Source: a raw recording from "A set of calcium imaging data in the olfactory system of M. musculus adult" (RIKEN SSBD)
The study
In vivo two-photon GCaMP imaging at several levels of the adult mouse olfactory system, comparing activity during different kinds of nasal airflow and during odors at several dilutions.

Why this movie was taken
It is one trial of a series with guaiacol or acetophenone under continuous or periodic airflow. Here the labels suggest guaiacol 1:1000 with continuous airflow instead of sniff pulses; the odor itself may be pulsed. The cells are mitral/tufted cells of the olfactory bulb, probably their dendrites in glomeruli (inferred). The GCaMP variant is not recorded. Both panels show the same 509 x 24 µm strip, 0.66 µm per pixel. Top, gray: fluorescence. Bottom: dF/F against the mean of 39-44 s, blurred by 4 µm (black no change; red, yellow, white increases of 30, 80, 150% or more; blue -25%, cyan -50%). 377 frames, 0.106 s apart, each the mean of 3 scans, cover 39.0 to 78.9 s of a 79 s recording. Stimulus times are unknown. Motion and bleaching are not corrected and detector offset is not subtracted, so drift or fading can appear as colour.

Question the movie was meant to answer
Does calcium change along the strip during this trial, and if so where, when and in which direction?

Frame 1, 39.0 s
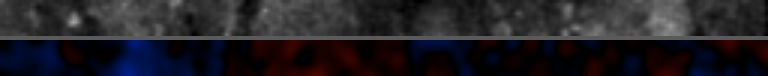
Mitral and tufted cells carry the olfactory bulb's output, and this strip probably crosses their apical dendritic tufts in several glomeruli. In the mouse, sensory neurons expressing the same odorant receptor converge on a glomerulus and release glutamate onto these tufts. Depolarisation then admits calcium through voltage-gated channels and NMDA receptors, which brightens GCaMP, while periglomerular and granule cells provide inhibition that can lower it. Inhalation normally delivers odor in pulses, and airflow itself can excite sensory neurons mechanically, so the bulb follows the sniff rhythm. Steady airflow should remove that rhythm, letting the trial test how guaiacol drives or suppresses each glomerulus without it.

For now the tissue appears close to rest. Resting GCaMP fluorescence outlines broad patches tens of micrometres wide, one about 65 µm across, a plausible size for glomerular neuropil, with darker gaps and small bright spots that could be dendrites or cell bodies. The dF/F shows only weak, mixed deviations: that wide patch sits slightly above its baseline mean and a neighbouring stretch modestly below. Because this moment belongs to the baseline window, these are probably spontaneous fluctuations, noise or slight movement, and no strong response is visible yet.

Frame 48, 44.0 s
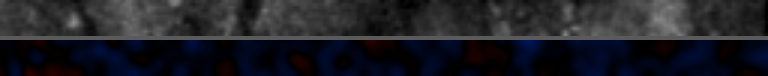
The bulb stays near rest, with no sustained rise or fall in calcium anywhere along the strip. What remains is weak, short-lived fluctuation. The glomerulus-sized patch that began slightly below its mean is modestly above it around 40.7-41.5 s and back near zero by 42.3 s. Another wide patch dips at 40.7 s while the first is raised, and one end of the strip brightens briefly at 43.1 s.

These deviations fill whole patches and differ in sign between them, while the dark gaps and bright spots hold their places. That favours loosely shared activity within each patch over sideways movement or a global brightness change, though small focus shifts and noise remain possible. Tufts in one glomerulus share sensory input and are coupled electrically and by glutamate spillover in other work, so spontaneous drive could plausibly move them together.

By 44.0 s deviations are faint everywhere, so nothing here looks like an odor response. This whole interval defines zero, so later changes should be judged against these fluctuations.

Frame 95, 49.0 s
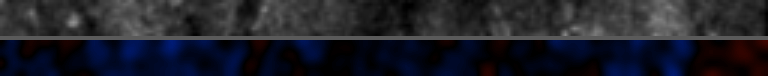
The bulb still shows no sustained calcium response: tufts in every patch swing within a few percent of their baseline and return within about a second. The glomerulus-sized patch that also fluctuated in the baseline dips at 45.7 s, recovers by 46.4 s and is modestly low again at 49.0 s. The dim neuropil at the far end, beyond the brightest patch, rises weakly at 45.7, 47.3 and 49.0 s, falling back to near zero between. Its low resting fluorescence makes small changes look large as dF/F, and these rises are no bigger than its ordinary fluctuation.

At those moments much of the rest is slightly low, but across the whole interval the end tufts show no consistent relation, positive or negative, to any other patch. A lasting push and pull between glomeruli, or a focal tilt that dims one end while brightening the other, should have left such a relation, so neither is supported here. No 0.6 s breathing-like rhythm stands out either. If guaiacol has already arrived, it has not lastingly driven or suppressed these glomeruli; the end patch needs to stay raised to count as a response.

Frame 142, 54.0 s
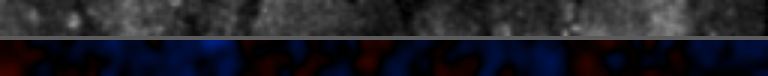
The tufts in the dim end patch probably undergo a brief, shared calcium rise, the clearest change so far, but no patch settles into a lasting response. The end patch is near baseline at 51.5 s, is raised on and off from 51.7 s, peaks at about 13% near 52.3 s across its width, and is back near zero by 52.7 s. A short run of sensory input, spread by coupling among tufts, could do this, with GCaMP fading as calcium is pumped out. The adjoining bright patch dips by a few percent at the peak, but it rises and falls during the rest of the event, so lateral inhibition has little support. Another broad patch is mildly raised at the same time, which argues against simple whole-field dimming.

The glomerulus-sized patch that was low at 49.0 s is often modestly low but reaches baseline or above at 51.5 s, so sustained suppression is unproven. My demand that a response stay raised was too strict: pulsed odor could evoke brief transients, so repetition at stimulus times is the better test.

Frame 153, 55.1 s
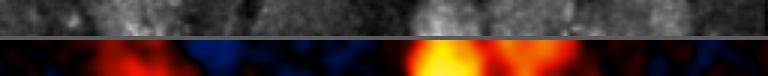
The tufts of three glomerulus-sized patches are suddenly excited, the first response well above the resting fluctuations. All three stay near or slightly below baseline through 55.0 s, then by 55.1 s one patch that was dim at rest, about 45-50 µm wide, gains roughly 70-85%. Its neighbour across a narrow gap rises by about 40%, and a distant patch by only about 20%, as if its volley were just beginning.

So fast an onset fits a synchronous volley from sensory neurons, probably guaiacol reaching the epithelium, with glutamate opening the way for calcium entry throughout each tuft. The unequal sizes would then reflect how well each glomerulus's receptor binds guaiacol and how soon its input arrives, though a pressure change at valve opening could also contribute. Landmarks hold their places and the brightest resting patch barely changes, which argues against movement.

The dim end patch does not join by this moment. The low stretch beside the distant responder was already low, so new inhibition there is unproven.

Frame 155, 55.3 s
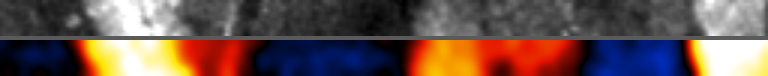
Guaiacol, if that is the drive, recruits glomeruli in sequence, and the tufts already excited start to lose calcium signal as others climb. The first pair climbs to its peak at 55.2 s, about 100% and 50% above baseline, then falls to nearly half that by 55.3 s. The distant responder goes from about 20% to about 90% at 55.2 s and well over 100% at 55.3 s. The dim end patch, still at rest at 55.1 s, gains about 40% by 55.2 s and reaches about 150% by 55.3 s. Its sharp border suggests a separate glomerulus.

Differences in receptor affinity, odor access across the epithelium or local inhibition could stagger these onsets. The early fall is fast for GCaMP clearance alone, so calcium entry must stop abruptly, through a short sensory volley or inhibition. The brightest patch, beside the end one, and the broad quiet patch dip by about 5-10% at the same time. Lateral inhibition could do this; a small focal shift is possible, though no landmark moves by more than a fraction of a micrometre. The previously low stretch beside the distant responder is now raised, which argues against sustained inhibition there.

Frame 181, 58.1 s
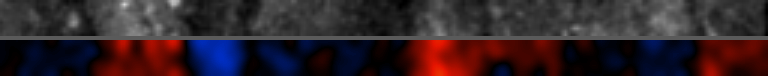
The excited tufts fire in a rhythm, one volley about every 0.6 s, from the first response onward. The adjoining pair peaks at 55.2, 55.9, 56.5, 57.1 and 57.7 s and falls between peaks, completely after the first volley and to roughly a quarter above baseline in the stronger glomerulus later. The distant tufts keep the same rhythm, but their peaks shrink steadily after the second, from about 130% to 85% at 57.8 s, and their troughs sink from about 57% to 12% at 58.1 s. The pair's later peaks hold constant, so the distant tufts lose excitation while the shared drive continues. Adaptation of their own sensory neurons, presynaptic inhibition or growing local inhibition could do that.

The end glomerulus behaves differently again. Its one large response peaks near 55.6 s and decays to about 10% by 57.1 s, leaving only small rises when the pair is in its troughs. Fast adaptation of its input fits that course.

Pulsed odor, residual breathing or bulbar circuits could set the period. No 0.6 s rhythm was present in these tufts before the response, which counts against breathing. The brightest patch dips by about 10% shortly after each volley, possibly through lateral inhibition. The last fall, at 58.1 s, is another trough on schedule.

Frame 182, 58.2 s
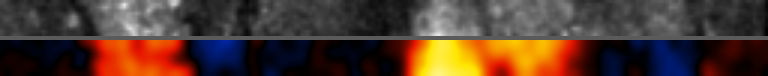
The same three glomeruli are excited again, the sixth volley, and 58.1 s was the trough before it. Within about 0.1 s the tufts of the adjoining pair climb together, one from roughly a quarter above baseline to about 100% in its core, its neighbour from weakly raised to about 50-65%. The distant responder rises from about 12% to about 40%. A jump this fast and shared probably reflects another synchronous sensory volley, arriving 0.6 s after the last.

The end tufts move the other way, from modestly raised to nearly baseline. They also peaked as the pair fell in the first volley, so differently timed input or inhibition probably acts alongside the adaptation that ended their large response.

A focal shift would not readily explain such selective increases. The stretch beside the distant responder and the brightest patch beside the end glomerulus stay low through the rebound, so inhibition there is possible but unproven.

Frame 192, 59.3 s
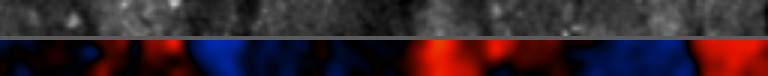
The excited glomeruli are being driven rhythmically, with the end glomerulus out of step. In the adjoining pair, the tufts peak near 58.3-58.4 s, collapse by 58.7 s, peak again near 59.0 s and fall by 59.3 s. The stronger one reaches about 130-150% at both peaks and drops to about a quarter above baseline. The distant responder cycles with them, but its peaks keep shrinking, to about 70% and then 65%, and its troughs now almost touch baseline. The end tufts do the reverse: near rest at the peaks, modestly raised at 58.7 s and up by about a quarter at 59.3 s.

The troughs lie about 0.6 s apart, as they have since the first volley. Slow breathing could have that period, but these tufts carried no such rhythm before the response. Repeat trials of this series with periodic airflow show the same 0.6 s period before odor, so delivery in pulses at the artificial sniff rate is more likely. Inhibition or delayed input could place the end tufts in the opposite phase. The falls are steep for GCaMP, so calcium entry must stop almost completely between volleys.

The stretch beside the distant responder is lowest in the troughs and recovers at each peak, following that glomerulus.

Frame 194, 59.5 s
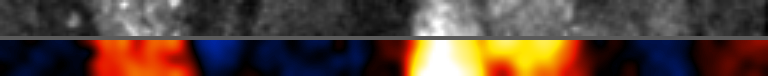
The rhythm holds for another cycle, and this rise shows the excited glomeruli are not recruited quite together. The tufts of the adjoining pair lead: from the 59.3 s trough they are already climbing at 59.4 s, while the distant responder is still near baseline. By 59.5 s the stronger of the pair reaches about 130-150%, its neighbour about 70-80%, and the distant tufts jump to roughly 40%, their fine processes brightening in place. The distant peak then follows at 59.6 s. Measured at half-rise, the delay is only about 0.04 s, less than one frame, though slightly longer than the roughly 0.02 s of the preceding cycles.

A weaker-binding receptor reaching threshold later, or odor arriving later at its sensory neurons, could produce a delay. Because it lengthens as the distant response weakens, slower recruitment of a fading input fits better than a fixed difference in arrival. A delay of any kind argues against one shared focal shift causing these rises.

The end tufts decline from about a quarter above baseline to weakly raised, again opposite the pair. The stretch beside them recovers toward baseline, while the one beside the distant responder is still low.

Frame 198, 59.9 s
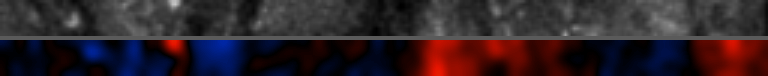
The sensory volley ends and the excited tufts clear their calcium signal, completing another cycle about 0.6 s after the 59.3 s trough. The adjoining pair holds its peak through 59.6 s, then falls steeply: by 59.9 s the stronger glomerulus keeps roughly a quarter above baseline and its neighbour is only weakly raised. The distant tufts peak at about 50% at 59.6 s, lower again than the last volley, and reach about baseline by 59.9 s. Only a bright spot at their edge stays raised, perhaps a cell body or thick dendrite clearing calcium more slowly.

The end tufts stay low through 59.7 s, then climb to about a fifth above baseline as the others collapse. That repeated opposition supports delayed input or release from inhibition.

Signal roughly halving per frame is fast for GCaMP, so calcium entry must nearly stop between volleys. Beside the distant responder, a thin process brightens at 59.6-59.7 s and then fades as its surroundings dip, rising and falling with that glomerulus. Bright landmarks keep their place and the quiet patches keep their internal pattern, so changing calcium there is more likely than focal movement.

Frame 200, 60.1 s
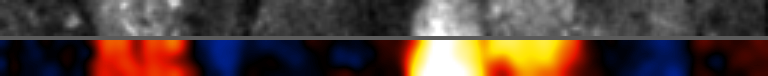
Another sensory volley, the ninth, reaches the tufts on schedule, about 0.6 s after the last. The adjoining pair leads: by 60.0 s the stronger glomerulus has climbed from about a quarter above baseline to roughly 80-100%, and its neighbour from weakly raised to about 50-60%. The distant tufts are still near baseline then. By 60.1 s they rise to only about 30%, less than in any earlier volley, while the stronger of the pair reaches about 130-150%.

Their delay at half-rise is now about 0.06 s, longer than in the middle volleys, so it is not a fixed property such as arrival time alone. A delay that grows as the response shrinks would fit an input that takes longer to reach threshold as it adapts or is inhibited. Fine processes in the distant tufts brighten in place, so a real calcium rise is more likely than movement.

The end tufts again fade as the others rise, sinking from about 15-20% to weakly raised. The stretch beside the distant responder stays low throughout this rise, deepening in each trough but no longer recovering to baseline at the peaks.

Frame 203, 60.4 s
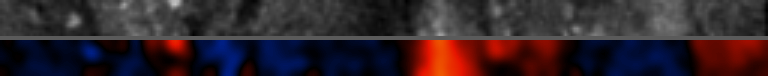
The sensory drive lapses again and the tufts lose their calcium signal, with the distant glomerulus late in falling as it was in rising. The adjoining pair is already declining at 60.2 s while the distant tufts hold their peak, 0.6 s after their last one. By 60.4 s the stronger of the pair keeps roughly 40%, its neighbour is only weakly raised, and most of the distant tuft is at or slightly below baseline. A lag on both limbs points to delayed input more than to a higher threshold alone, which should delay the rise without prolonging the peak.

The bright spot at the distant tuft's edge again outlasts its surroundings, supporting slower clearance in a cell body or thick dendrite. The end tufts, nearly at rest at 60.2 s, climb to about 20% as the others fall, probably through later input or release from inhibition.

The widest patch also becomes slightly low, so broad inhibition or focal movement may steepen the decline.

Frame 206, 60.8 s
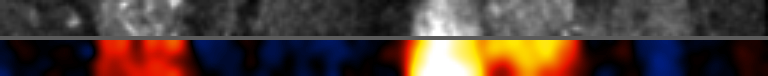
The tenth sensory volley re-excites the tufts about 0.6 s after the last, and it drives the pair fully while the distant glomerulus barely follows. The adjoining pair bottoms out at 60.4-60.5 s; by 60.6 s the stronger glomerulus jumps from roughly a quarter above baseline to about 120-140%, and its neighbour from about 20% to about 60-70%. The distant tufts are then only returning to baseline, and reach just 25-30% by 60.8 s. Their peaks have fallen in almost every cycle, from about 130% at the second volley, while the pair's have stayed constant since the third. Their sensory neurons may be adapting, or inhibition confined to that glomerulus may be growing; the shared drive has not weakened.

At 60.5 s the distant tufts fall about 10-15% below baseline, which the earlier troughs did not do clearly. A fine process fades there and returns in place, but landmarks elsewhere hold still, so loss of ongoing calcium entry fits better than focal movement. The stretch beside them dips and partly recovers on the same schedule.

The end tufts again fade to nearly rest as the others climb, preserving their opposite phase.

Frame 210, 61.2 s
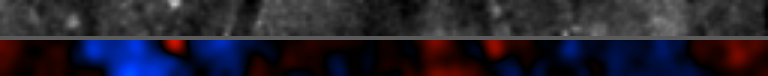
The sensory drive lapses again, and this time the tufts lose almost all their extra calcium. The stronger glomerulus of the pair falls from about 130% to under 10% by 61.2 s, about halving each frame, and its neighbour reaches baseline. Earlier troughs kept about a quarter in the stronger one because the next volley was already starting by then. The 0.6 s rhythm places a trough here and puts the next rise just after it, so the unusually deep fall is the first hint, not yet proof, that guaiacol has stopped.

The distant tufts stay near their small peak through 60.9 s, then drop about 15-20% below baseline, deeper than any trough before. Only the bright edge spot stays raised, again suggesting slower clearance. Quiet patches and landmarks keep their places, so this is more likely a real loss of resting calcium than a focal shift. It continues the decline of this glomerulus's response, through adaptation or inhibition that now reaches its spontaneous activity.

The end tufts climb only to about 10% as the others fall, keeping their opposite phase.

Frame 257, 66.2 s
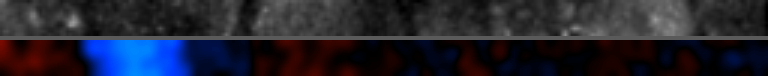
The rhythmic excitation has ended, and the distant glomerulus that responded with it is now strongly suppressed. No volley follows the tenth: the pair misses its next beat, due near 61.4 s, and all later ones, so the drive has probably stopped with the odor after about six seconds. The distant tufts sink without a break from the last trough to about 30% below baseline by 62.0 s, 35% in the core, and stay there through 66.2 s. The adjoining pair dips about 5% at first and then rests near zero, and the end tufts are weakly low.

A signal can fall this far only if the tufts held appreciable calcium at rest, probably from spontaneous firing. Granule or periglomerular inhibition, afterhyperpolarisation or reduced sensory release after the odor could silence that activity. In other mice, suppressed mitral/tufted glomeruli often showed glutamate input falling below baseline too (PMC8059884), which favours reduced input. The suppression ends sharply at the glomerulus's borders while a bright spot just outside holds its place and brightness, so focal movement and bleaching are unlikely.

The edge spot dims through about 64 s, consistent with slow clearance. The neighbouring stretch drifts back toward baseline, so lasting inhibition there remains unproven.

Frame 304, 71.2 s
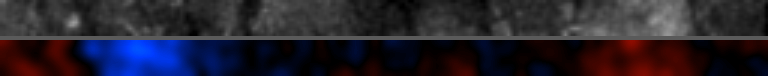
The suppressed distant glomerulus is slowly regaining calcium, while no patch shows a new volley. Its tufts hold about 30% below baseline through 67.4 s, then ease to roughly 20% below by 71.2 s, flanks and core recovering in proportion. Reversal argues against bleaching.

A deficit that outlasts the volleys by about ten seconds is too slow for GCaMP clearance or single fast inhibitory potentials. It fits reduced spontaneous input from adapted sensory neurons, presynaptic inhibition of their terminals, a long afterhyperpolarisation or persistent interneuron firing; the movie cannot separate these. A fine process inside the glomerulus becomes clearer from about 69.5 s, through returning calcium or a small focus shift.

The glomerulus with the brightest resting signal, which dipped with each volley during the odor response, is now mildly raised, by about 5% on average and up to 10% in single frames. That may be renewed spontaneous activity or a rebound, but it is close to the baseline fluctuations. The adjoining pair and end tufts stay near rest.

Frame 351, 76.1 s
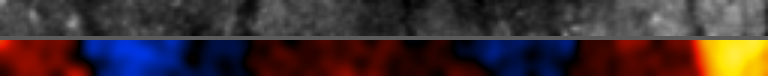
Activity changes along the whole strip at about 73.3 s, and the tufts of the end glomerulus are then strongly excited. Within about 0.3 s the broad quiet patch, the brightest patch and the glomerulus at the opposite end from the excited one rise by about 10-15% and stay raised. One or both of the pair that led the odor response, and the already suppressed distant glomerulus, fall: the weaker of the pair to about 10% below baseline, the distant tufts from about 19% to 26% below. The end tufts start from rest at 73.4 s, gain about a third by 73.7 s and reach 120-130% near 74.5 s, before easing to about 80% at 76.1 s. This rise takes about a second, far slower than their 0.1 s onset with the odor, and it is not pulsed at 0.6 s.

Borders and landmarks stay put, so real calcium changes are more likely than movement. So many glomeruli shifting together, in both directions, suggest a common cause such as a change in airflow or pressure, another stimulus or a change in brain state; stimulus times are unknown. In other work airflow alone drives sensory neurons in many glomeruli, with strengths that differ between them (PMC13116878), which would fit the mixed amplitudes and the end glomerulus's strong answer. Lateral inhibition could contribute to the falls. The distant tufts then resume recovery, to about 15-20% below.

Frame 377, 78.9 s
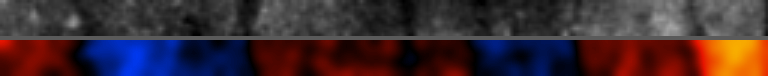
The end glomerulus is losing its excitation gradually, so its sensory drive is probably adapting rather than stopping. Its tufts dip to about two-thirds above baseline near 76.3 s, recover to 85-90% by 76.8 s, then ease to about 55-60% by 77.9 s and stay near there when the recording ends. GCaMP in these same tufts fell almost to rest within about 1.3 s of its odor peak, so calcium must still be entering now. The swings are slow and shallow, without the 0.6 s rhythm of the odor volleys, which favours steady drive. Continuous airflow exciting its sensory neurons is plausible, but the stimulus is unknown.

The distant glomerulus is still 10-15% below baseline and recovering slowly. Its suppression therefore lasts at least 17 s, consistent with reduced input or prolonged inhibition. The other patches keep the offsets they took on at about 73.3 s, raised about 8-14% in the quiet glomeruli and about 6% low in the weaker of the pair. Because these began together and abruptly, they are more likely a real change in drive than drift.

The trial thus shows rhythmic excitation in three glomeruli, fading to lasting suppression in one of them, and a later shift along the strip led by the end glomerulus.

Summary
Mitral and tufted cells receive glutamate from odorant receptor neurons in glomeruli, where depolarisation admits calcium and brightens GCaMP; interneurons and reduced input can lower it. From 39 to 55.0 s the tufts only fluctuated weakly around rest. At 55.1 s an adjoining pair of glomeruli and, slightly later, a distant one were abruptly excited, and by 55.3 s the end glomerulus had joined, probably as guaiacol arrived. Ten volleys followed, 0.6 s apart, from 55.2 to 60.8 s. The pair answered all ten, with constant peaks from the third on. The distant tufts faded from about 130% to 25%, and then fell below baseline. The end tufts gave one large response, over by about 57 s, then small rises in the opposite phase. The distant glomerulus stayed about 30% below baseline until about 67 s and was still 10-15% below at 78.9 s. At about 73.3 s several glomeruli shifted together, some up and some down, and the end one rose to about 125% by 74.5 s, easing to about 55-60%.

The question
Calcium changes along the strip, and the movie shows this clearly for four glomeruli. Three rise from 55.1 s and the fourth by 55.2-55.3 s, with borders and landmarks in place. Three of them peak ten times until 60.8 s, and no volley follows. The distant glomerulus stays below baseline from about 61 s to the end; the end one rises again from 73.4 s, within a strip-wide shift. Weaker decreases occur too: the brightest patch dips about 10% shortly after each volley, with its pattern unmoved. The cause is answered only partly: stimulus times are unknown, so linking the rises to guaiacol, and the 73.3 s shift to airflow, is inference.

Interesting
First, excitation was rhythmic although the label suggests continuous airflow. The tufts carried no 0.6 s rhythm before or after the response, whereas trials of this series with periodic airflow show that period before odor. Odor or flow delivered in pulses at the artificial sniff rate therefore fits better than breathing, though bulbar circuits are not excluded. I am confident of the rhythm, fairly confident of pulsed delivery; recording valve timing and respiration would settle it.

Second, one shared drive produced three different courses: constant in the pair, fading over ten volleys in the distant glomerulus, and nearly gone within 2 s in the end one. Adaptation of each glomerulus's sensory neurons or local inhibition could cause this. The distant tufts also lagged the pair, by about 0.1 s at onset, 0.02 s in the middle volleys and 0.07 s at the end as they weakened. A repeat trial shows the same fading and lag. I am sure of the fading, moderately sure of the small lags; imaging sensory terminals and tufts together, with inhibition blocked, would test the cause.

Third, the distant glomerulus was then suppressed for at least 17 s, as in the repeat trial for the roughly 8 s its record continued. Its decline began during the odor, so fading and suppression may share a cause, such as adapted sensory input or prolonged inhibition. I am fairly sure of the suppression, unsure of the mechanism; presynaptic GABA-B blockade and glutamate imaging would help, and odor-free airflow steps would test the 73.3 s shift.

